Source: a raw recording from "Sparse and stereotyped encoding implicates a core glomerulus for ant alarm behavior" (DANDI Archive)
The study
The authors image odour-evoked calcium in the antennal lobe, the brain's first smell centre, of living clonal raider ants (Ooceraea biroi), giving alarm pheromones, general odorants or paraffin oil (negative control). They ask how alarm pheromones are represented across glomeruli and how alike this is between individuals.

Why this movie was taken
It is one of many recordings in that collection, here with a general odorant, undiluted isopropanol, given from 2.3 to 7.3 s. The ant is a worker 97-104 days into adulthood, expressing GCaMP6s in olfactory sensory neurons (ObirOrco-QF2, 15xQUAS-GCaMP6s; also ie1-DsRed); their axons end in the glomeruli, which brighten as calcium rises. Right antennal lobe; stated orientation up lateral, right anterior, but the picture may be rotated or mirrored. Two-photon, 0.83 volumes/s, 40 frames, 0 to 47.18 s, 0.385 µm per pixel. Left: fluorescence, dim planes brightened up to 5-fold, fixed contrast. Right: largest dF/F among planes against the first two volumes, black 0% or less to white +204%; falls are not shown. Both project 8 of 33 planes, 15 µm apart (35-140 µm deep), so depth is lost. Sideways shifts were cancelled plane by plane; depth drift and bleaching were not corrected, and movement can cause speckle, patches or bright edges on the right.

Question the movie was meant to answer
Does fluorescence in the antennal lobe change around the isopropanol stimulus, and if so where, when and for how long?

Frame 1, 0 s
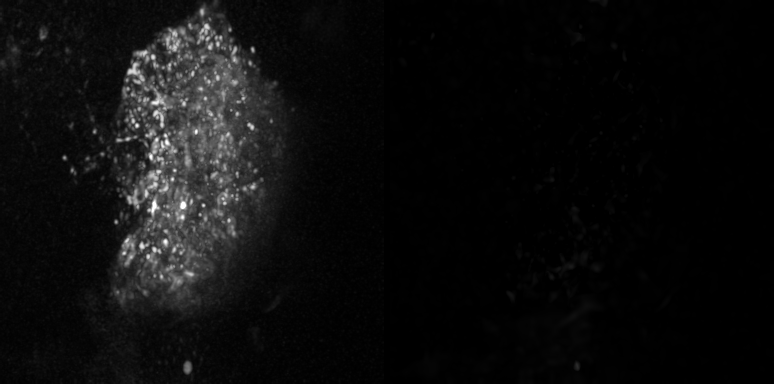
The olfactory sensory neurons are at rest here, about 2.3 s before isopropanol arrives. Their cell bodies lie in the antenna; what fills this view is their axons, which enter the antennal lobe and end in glomeruli, knots of neuropil where they synapse onto projection neurons and local interneurons. In insects generally, neurons carrying the same odorant receptor converge on one glomerulus, so an odor becomes a spatial pattern of activity; clonal raider ants have about 500 glomeruli. Odor binding opens receptor-Orco channels in the antenna, spikes run down the axons, and calcium enters the terminals, where GCaMP6s brightens. It reports sensory input, not the lobe's output.

GCaMP6s in the resting terminals outlines the elongated lobe as a hazy neuropil studded with bright puncta, probably dense axon swellings or bundles, with a few thin processes trailing beyond one edge. Brightness here reflects indicator amount and tissue depth as well as resting calcium, so bright spots are not necessarily active. The dF/F map is almost black, with faint flecks toward one end of the lobe, but this volume is part of its own baseline, so near-zero change is expected. The test is whether isopropanol recruits few glomeruli or many, and for how long.

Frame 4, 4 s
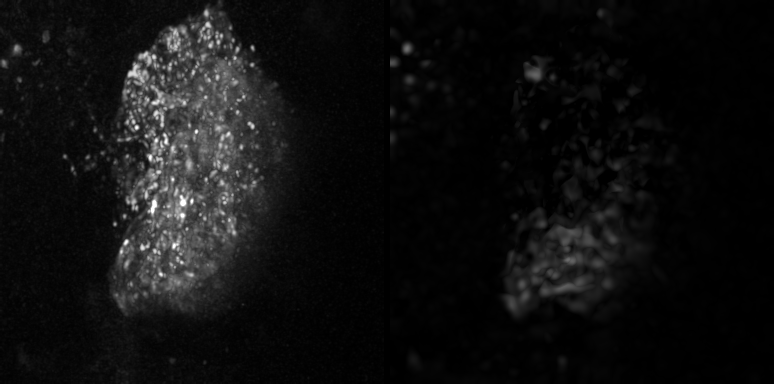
Within about 1.3 s of isopropanol onset, the GCaMP6s signal rises across a continuous territory at the blunt end of the lobe, while the rest shows mostly weak, patchy increases. Raw fluorescence in that territory climbs about 11% above its pre-odor level, and the lobe as a whole about 4%. If this is calcium, isopropanol is probably depolarizing sensory axons that serve many neighbouring glomeruli, plausible for an undiluted odorant, since many receptors may respond weakly at high concentration. The rise is modest, well below the map's ceiling. A small separate patch on the lobe's edge near the tapered end is also brighter, by about 11% in raw fluorescence.

Movement is a serious alternative. The volume beginning at odor onset shows compact patches scattered over the whole lobe and also outside it, and most vanish one volume later. In the raw view, the bright puncta rearrange and the stretch of fine process nearest the lobe dims while its outer swellings do not, suggesting that tissue moved in depth. Such a shift could bring brighter neuropil into the sampled planes without any calcium entry. A response should hold its place through the odor and then decay; displacement need not follow the stimulus.

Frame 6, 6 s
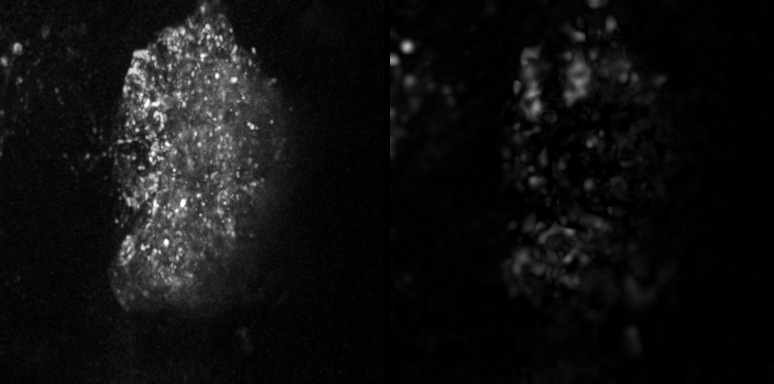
The sensory axons at the blunt end do not sustain the broad rise, although isopropanol is still flowing. Raw fluorescence there falls from 11% above its pre-odor level at 4 s to 8% at 5 s and 1% at 6 s, while the map breaks into curved bands and then dimmer fragments. Receptor adaptation could shrink a response, but it would not readily redraw an even territory as arcs. Arcs like these are expected when structured neuropil shifts against its baseline position, and the puncta rearrange again in the raw view. Displacement therefore shaped this pattern, but a weak, broad calcium rise beneath it remains possible: two other workers given the same odor brighten gently over much of the lobe, and more steadily.

Two compact patches now stand out toward the tapered end. The territory along the lobe's edge, whose first patch was visible at 4 s, has lengthened and stands 23 to 26% above its pre-odor raw level; the inner patch has just strengthened, by about 12%. Tissue around the lower part of the edge territory gains only about 5%. These could be glomeruli receiving isopropanol-driven input, but similar spots outside the lobe keep movement a live explanation. Whether they stay in place until odor offset is the next test.

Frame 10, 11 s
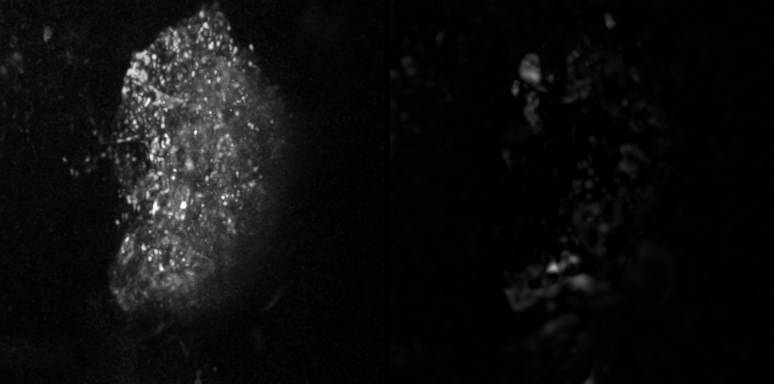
The sensory axons of a compact territory along the lobe's edge, near the tapered end, now behave most like an isopropanol response. Raw fluorescence in its lower part peaks about 31% above the pre-odor level at 7 s, as odor ends, and falls to about 7% by 11 s. Its upper part stays 23 to 25% up from 8 to 11 s, and by 10 to 11 s a rounded body there fills evenly in the raw view, as a glomerulus should when calcium enters its terminals. By 10 to 11 s the tissue around it changes by about 3% or less, and the pre-odor volumes that match this depth best show no such rise. In two recordings of this ant given alarm pheromones, a glomerulus brightens within a few micrometres of the same place, outlasts the odor, and likewise shifts its brightest part along the edge as the lobe moves. One glomerulus slipping in depth, or two with different time courses, could explain the two parts. Slow calcium clearance and indicator decay would fit the tail.

The inner patch also peaks at about 7 s and is only faint by 10 to 11 s, but its raw gain is smaller, about 16% against 6% around it.

Most of the rest argues for movement. At about 7 s patches and arcs flare across the whole lobe, then mostly vanish within one volume, too fast for typical GCaMP6s decay. A branched process near the edge territory becomes clearer in the raw image, so the sampled tissue has probably shifted in depth. The fresh band at the blunt end by 11 s could therefore be new structure rather than late calcium entry.

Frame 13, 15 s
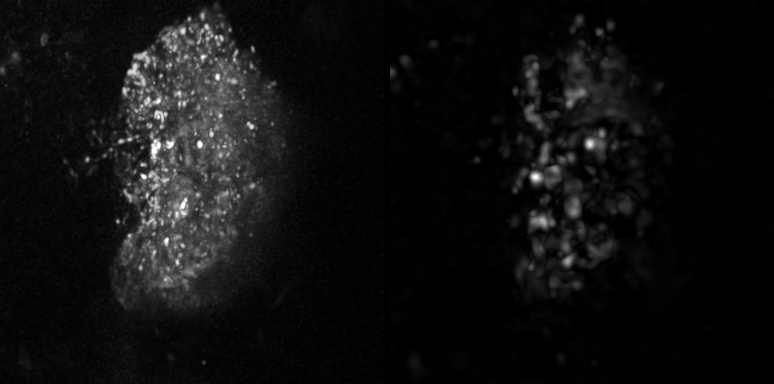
About 7 s after isopropanol ended, the sensory axons of the edge territory near the tapered end are fading, as a decaying response would, though unevenly: raw fluorescence there is down from 23 to 31% above the pre-odor level at its peaks to roughly 11 or 12%. Elsewhere there is no orderly return to rest. The dF/F rise moves from one part of the lobe to another, more as tissue sliding through the sampled planes would do than lingering calcium. At the blunt end, the faint band grows into arcs by 12 s and rings around dark centres by 13 s, then largely breaks up by 15 s as rounded patches spread through the middle of the lobe. In the raw view the branched process seen at 11 s disappears and the puncta rearrange.

Two mid-lobe spots do hold their place and brighten from 12 to 15 s. Spontaneous or delayed input could do this, but the inner one matches a newly bright punctum in the raw view, so an axon swelling drifting into focus is likelier.

Signal at or beside the inner patch near the tapered end strengthens again without odor, although its raw fluorescence is only about 3% above baseline. That weakens the case for the inner patch as an isopropanol response.

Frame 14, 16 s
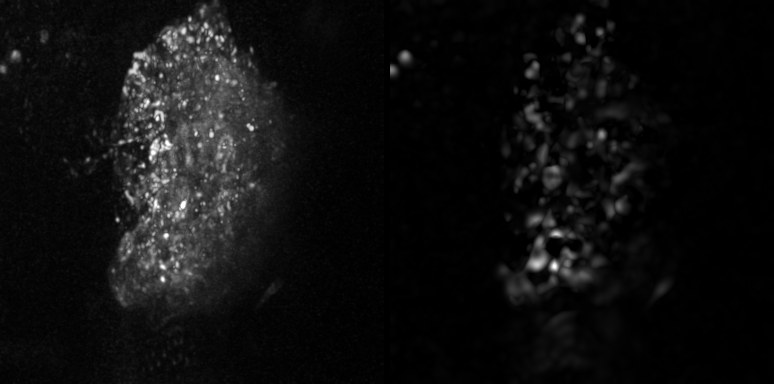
The sensory axons show no new odor-locked activity about 8 s after isopropanol ended; raw fluorescence in the edge territory is now within about 5% of its pre-odor level, and the lobe has most likely shifted in depth again. The two mid-lobe spots lose most or all of their rise within one volume, and the punctum matching the inner one disappears from the raw view. GCaMP6s rarely decays that fast, so this supports the earlier reading of axon swellings drifting through focus.

At the blunt end, bright crescents and spots now surround sharply dark centres. Neighbouring glomeruli could in principle rise selectively, but structures outside the lobe appear in the same volume: round bodies well away from it, a streak beside the blunt end and faint ripples beyond it. Their shared timing favours displacement over synaptic input.

One rounded patch, next to the vanished inner spot, keeps its place and much of its signal. It may be a glomerulus with spontaneous or late input, or tissue still displaced from baseline.

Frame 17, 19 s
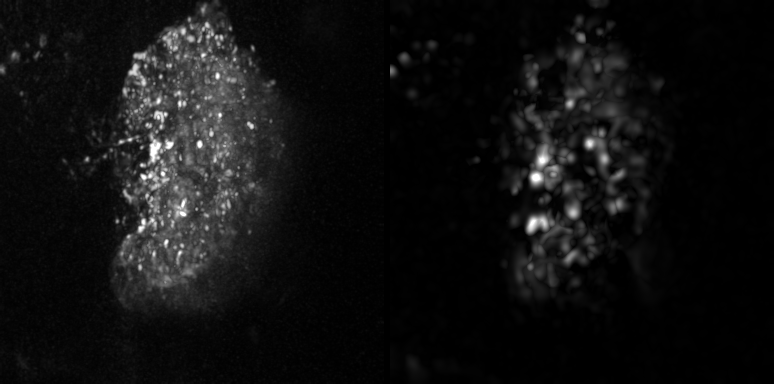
The sensory axons show no new response that can be tied to isopropanol, now about 12 s after it ended; the edge territory is back near its pre-odor raw fluorescence, and the lobe probably settles in one depth position, then jumps to another. The crescents around dark centres at the blunt end hold their place until 18 s, then vanish within one volume as strong patches appear mid-lobe. Spontaneous input could raise GCaMP6s that fast, but it would not erase the blunt-end pattern. In the raw view, the blunt end simultaneously becomes a hazy, rounded dome, its puncta rearrange and the streak beside it fades, as expected if different neuropil entered the sampled planes.

The rounded mid-lobe patch I left open as a possible active glomerulus is lost by 17 s and returns at 19 s as a ring with a bright centre, so displacement now explains it better. A pair of patches on the outer flank does persist throughout; late input is possible there, but so is a lasting offset from baseline.

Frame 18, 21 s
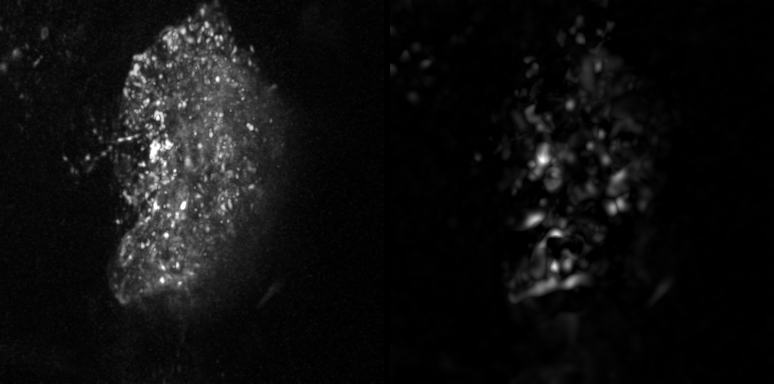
The lobe appears to return to the depth position it held before 19 s, and the sensory axons show no new isopropanol-tied response, now more than 13 s after it ended. Within about one volume, bright crescents and spots around dark centres reappear at the blunt end. In the raw view, that end loses its hazy dome and regains a sharp edge, and the streak beside it strengthens. Synaptic input could not readily restore all of these together, whereas tissue rocking between two depths would.

Most of the strong mid-lobe patches from 19 s fade or disappear, and one on the process-bearing edge changes from a double lobe into a single slanted patch. That loss is too fast and too selective for ordinary GCaMP6s decay.

The outer-flank pair, an elongated mid-lobe patch and a dimmer ringed one keep their places through this jump. Ongoing input to those glomeruli is possible, but their onset does not follow the odor, and a lasting offset from baseline remains likely.

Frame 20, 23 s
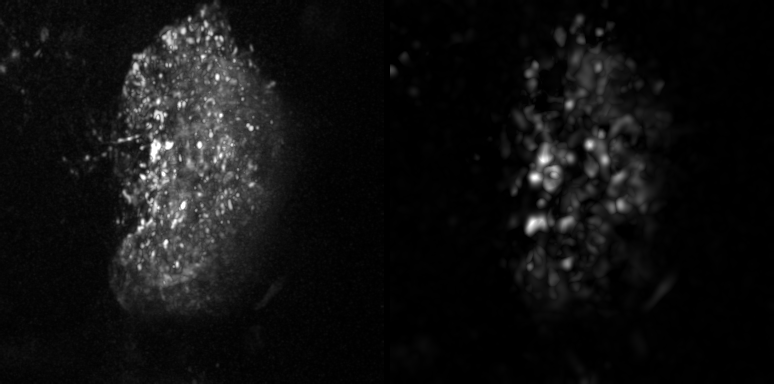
The lobe has probably rocked back toward its 19 s depth position, nearly 16 s after isopropanol ended, and the sensory axons show no new odor-tied response. By 23 s the blunt end again becomes a hazy dome in the raw view and its bright crescents vanish within one volume, while the slanted patch on the process-bearing edge regains its double lobe. Synaptic input would not readily reshape a glomerulus this way and then repeat it. The cause is not visible; muscle contractions around the esophagus, which passes through the insect brain, are one guess.

The return is neither abrupt everywhere nor exact. Several mid-lobe patches, including the ringed one, already strengthen at 22 s while the crescents remain, and the streak beside the blunt end, weak at 19 s, persists. A slow drift before the jump, or local deformation, would fit. The elongated patch stays and the outer-flank pair weakens, so spontaneous input there is possible but unproven.

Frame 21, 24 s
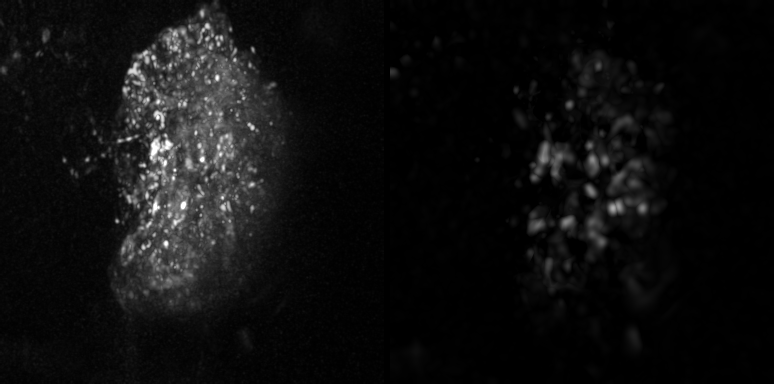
The lobe's tissue has probably shifted again, nearly 17 s after isopropanol ended, partly back toward its resting depth: the raw pattern resembles the pre-odor one more closely than at any time since about 12 s. The sensory axons show no new odor-tied response; raw fluorescence in the edge territory, which rose with the odor, is now at or slightly below its pre-odor level. Within one volume the ringed patch on the process-bearing side is replaced by elongated fragments, its bright neighbour breaks up and the double lobe shrinks to a dim slanted patch. The sharpness of these losses and the change in shape fit displacement better than GCaMP6s decay.

This is not a simple swing back to the 21 s state: the blunt end remains a hazy dome without its bright crescents, while the streak beside it gives way to a fainter spot. My two-position account was therefore too simple; several depths, or uneven deformation, fit better.

The outer half changes less. Its arc and the elongated mid-lobe patch keep their places, while the flank pair strengthens and a spot beside it brightens where it was faint. Spontaneous input could do this, but a lasting offset from baseline remains likely.

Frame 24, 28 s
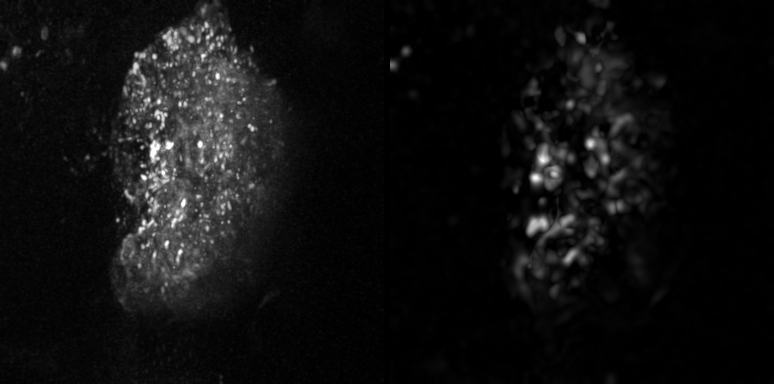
The lobe has probably kept shifting and deforming, and more than 20 s after isopropanol ended the sensory axons show no new odor-tied response. Within one volume, by 25 s, arcs around dark centres return at the blunt end, as the streak beside it and round bodies far from the lobe come into view. At 27 s faint ripples appear beyond that end, then vanish. This shared timing outside the neuropil argues against synaptic input.

The ringed patch with a bright centre also re-forms, strengthening from 25 to 28 s, and the slanted patch regains its double lobe. Earlier these forms appeared when the blunt end was a hazy dome; now they coexist with its arcs, which supports uneven deformation over a simple swing between two depths. A spot beside the steady elongated patch brightens, fades and returns at 28 s with a matching raw punctum, probably an axon swelling crossing focus. Gradual spontaneous input to the ringed patch remains possible, but its repeated shape favours displacement.

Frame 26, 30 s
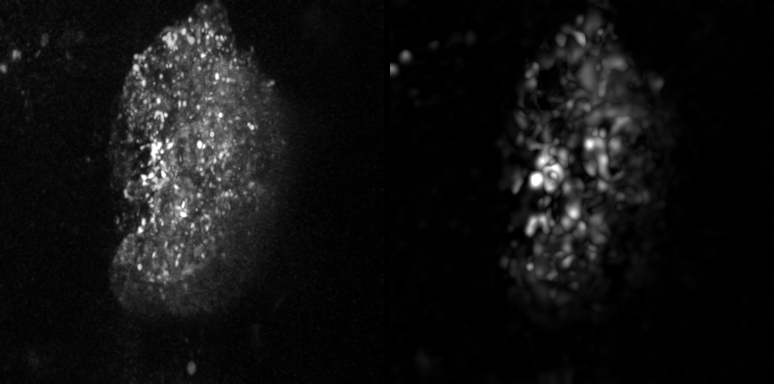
The lobe has probably drifted in depth again, more gradually than before; more than 22 s after isopropanol ended, the sensory axons show no new odor-tied response. The banded arcs near the blunt end break up by 29 s into rounded patches, which become more distinct by 30 s. Over the same two volumes, the raw blunt end smooths into its hazy dome, the fine processes beside the lobe and the streak fade, and a round body slides into view beyond that end. Calcium entry would not move a separate body.

The ringed patch and its bright neighbour are the best candidates for real input at this late time: they keep their places and brighten stepwise, as GCaMP6s would during sustained firing. But the ring's form recurs with the dome, as at 19 and 23 s, and rises spread through the mid-lobe and toward the tapered end while the double lobe opens into an arch. Spontaneous input may contribute, but slow displacement explains more.

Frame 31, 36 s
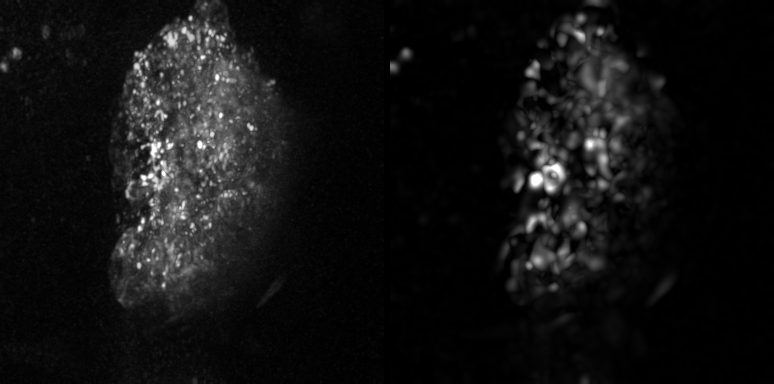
The mid-lobe sensory axons now keep a nearly steady pattern, while the blunt end keeps shifting, so the lobe is probably deforming unevenly rather than moving as one block. Nearly 29 s after isopropanol ended, there is no new odor-tied response. At the blunt end, a broad patch appears at 31 s, is lost by 33 s, gives way to different fragments by 34 s and has returned in similar form by 36 s. GCaMP6s decay would not erase and redraw terminals this way. The streak outside the lobe also strengthens and fades, and a separate round body comes and goes, which supports tissue motion.

The ringed patch, its bright neighbour and the elongated patch stay in place throughout. The ring dims around 34 to 35 s, then rebrightens while its neighbour barely changes. It now persists even when the blunt end is not a dome, so my argument from their coupling was too strong. Sustained spontaneous input to those glomeruli is possible, but a lasting depth offset fits better: the fine processes that faded by 29 s have not come back, and the same ring, neighbour and elongated patch occupy the same places in a recording of this ant given an alarm pheromone.

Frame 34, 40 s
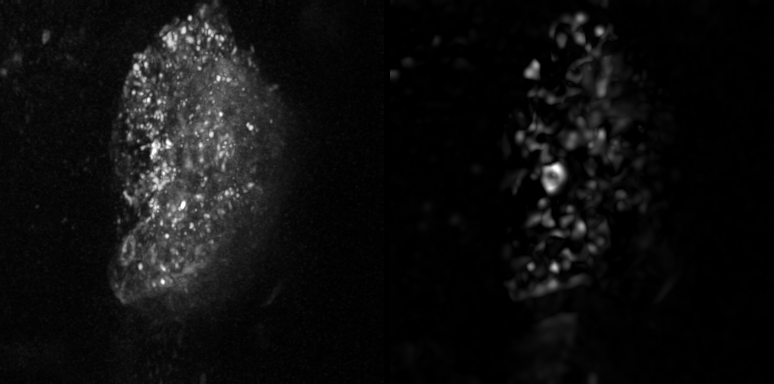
Most of the lobe has probably jumped back in depth toward its baseline position, nearly 33 s after isopropanol ended, and the sensory axons show no new odor-tied response. The mid-lobe pattern holds from 36 to 39 s. Then, within one volume, the ring's bright neighbour falls from near the map's ceiling to almost nothing, the elongated patch breaks into fragments and the weak rise across the outer half drops. GCaMP6s would rarely clear so completely in 1.2 s, and round bodies well outside the lobe fade at the same moment. The neighbour therefore no longer looks like a glomerulus with sustained spontaneous input.

The ringed patch keeps its place, shape and much of its rise. It may receive real ongoing input, or lie at a depth that moved less.

The blunt end follows its own rhythm: a band along its margin, with haze beyond, appears at 38 s, vanishes as the dome returns at 39 s, and reappears at 40 s. This again supports uneven deformation.

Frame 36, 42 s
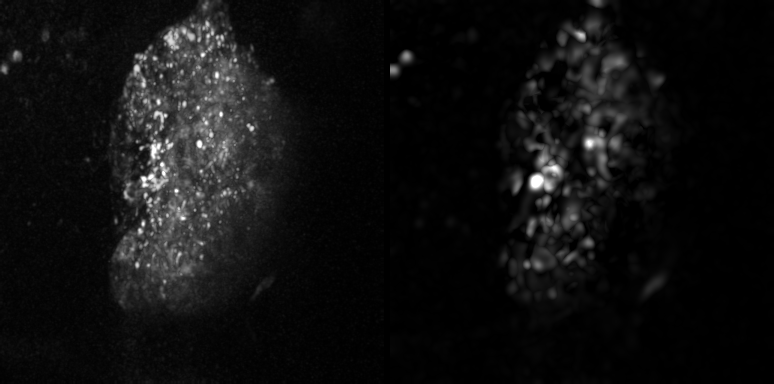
The lobe has probably shifted back toward the depth it held before 40 s, in two steps, and nearly 35 s after isopropanol ended the sensory axons show no new odor-tied response. The ring's bright neighbour, or a patch very close to its old place, reappears at 41 s and nears the map's ceiling by 42 s. The elongated mid-lobe patch re-forms, and the spot beside it brightens with a matching raw punctum, again fitting an axon swelling entering focus. A burst of input could raise GCaMP6s this fast, but round bodies well outside the lobe also come into view by 41 s, and the streak strengthens.

The ringed patch, my last candidate for sustained input, dims by 41 s and becomes lobed by 42 s. Falling calcium could dim it, but the changed outline suggests that it too is moving through the sampled planes. The blunt end follows slightly later, losing its marginal band and becoming a hazy dome at 42 s.

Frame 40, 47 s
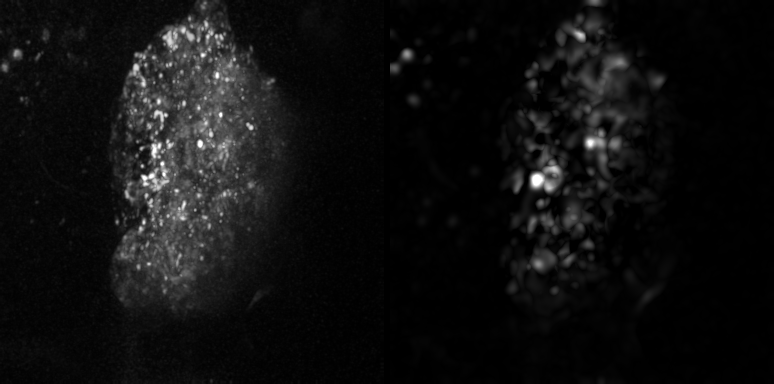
The lobe probably makes one brief shift, then settles near its 42 s depth, so recording ends almost 40 s after isopropanol stopped without an orderly return of the map to baseline; whole-lobe raw fluorescence ends about 7% below its starting level, through bleaching, depth or both. At 44 s the ringed patch brightens and rounds out while its neighbour shrinks; by 45 s both largely revert. Inhibition of axon terminals can make neighbouring glomeruli change oppositely, but ripples beyond the blunt end and bright contours within it appear at the same moment, which favours displacement. The blunt end smooths again by 47 s, and the streak fades as a round body that appeared outside the lobe by 45 s remains.

The ring, its neighbour and the elongated patch otherwise persist, probably through a lasting depth offset. Fluorescence therefore changes during odor, and the edge territory near the tapered end is the best-supported response: its raw fluorescence rose by 23 to 31% around 6 to 11 s, faded by about 18 s, and never came back to that height. The inner patch near it, peaking at about 7 s, and the brief rise at the blunt end remain weak candidates; movement could also hide small real responses.

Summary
Olfactory sensory neurons in the antenna detect odor and send axons into the antennal lobe's glomeruli; GCaMP6s in their terminals reports sensory input. Before isopropanol (0 to about 2 s) the axons are near baseline, as the dF/F calculation requires. By 4 s a modest, broad rise covers the blunt end (raw fluorescence about 11% up), but it is gone by 6 s, during odor. A compact territory along the lobe's edge near the tapered end rises from 4 s, reaches 23 to 31% above its pre-odor raw level between 6 and 11 s, and fades by about 18 s. An inner patch beside it peaks more weakly at about 7 s. From 12 s onward, rises appear, vanish and recur across the lobe, with the sharpest rearrangements around 17, 19 and 40 s. Raw puncta, fine processes and bodies outside the lobe often change in step, so the lobe probably shifts in depth and deforms unevenly. A mid-lobe ring and its bright neighbour are strong at 30 s and at 47 s; the neighbour nearly vanishes at 40 s. The map never returns cleanly to baseline.

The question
Yes, with limits. The best-supported response is in the edge territory, probably one or two glomeruli: it begins by 4 s, peaks between 7 and 11 s and lasts until roughly 15 to 18 s. Volumes with matching tissue texture but outside this period lack the rise, and a glomerulus at the same place brightens when this ant is given alarm pheromones. I hold this with moderate confidence. The inner patch (about 6 to 8 s) and the broad, brief rise at the blunt end (4 to 5 s) are weaker candidates. The strongest changes come later (19, 23, 30 to 39 and 42 to 47 s), do not follow the odor, and fit movement. A weak, restricted response would suit an older worker: lobe-wide isopropanol responses were far smaller in 60-day-old ants than in young ones, at 48% (PMC11265976). One trial, a two-volume baseline and projected depth leave exact place and duration uncertain.

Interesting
1. The edge glomerulus appears to respond to isopropanol and to alarm pheromones, so it may be broadly tuned. In young ants isopropanol does activate several alarm-sensitive glomeruli (PMC11265976). Confidence is moderate. Repeat isopropanol, pheromone and paraffin oil in one ant, in shuffled order, and measure this glomerulus in all 33 planes.

2. The mid-lobe ring and its neighbour outlast the odor, and at 44 s they change oppositely. Presynaptic GABA receptors mediate inhibition between glomeruli in Drosophila (PMC4994068), but the same shapes appear in this ant with another odor, so a drift to a different depth is likelier. What moves the brain is a guess; muscles around the esophagus are one possibility. Film the mouthparts while imaging, and add a calcium-insensitive marker to the same axons.

3. Bright puncta stud the neuropil, and fine processes extend beyond the lobe's edge until they fade at about 29 s. They may be axon swellings and stray or incoming sensory axons; I am moderately sure the puncta are structural, less sure of the processes' identity. Trace them in fixed brains with antibodies to GFP and synaptic proteins, using animals without GCaMP6s to exclude autofluorescence.

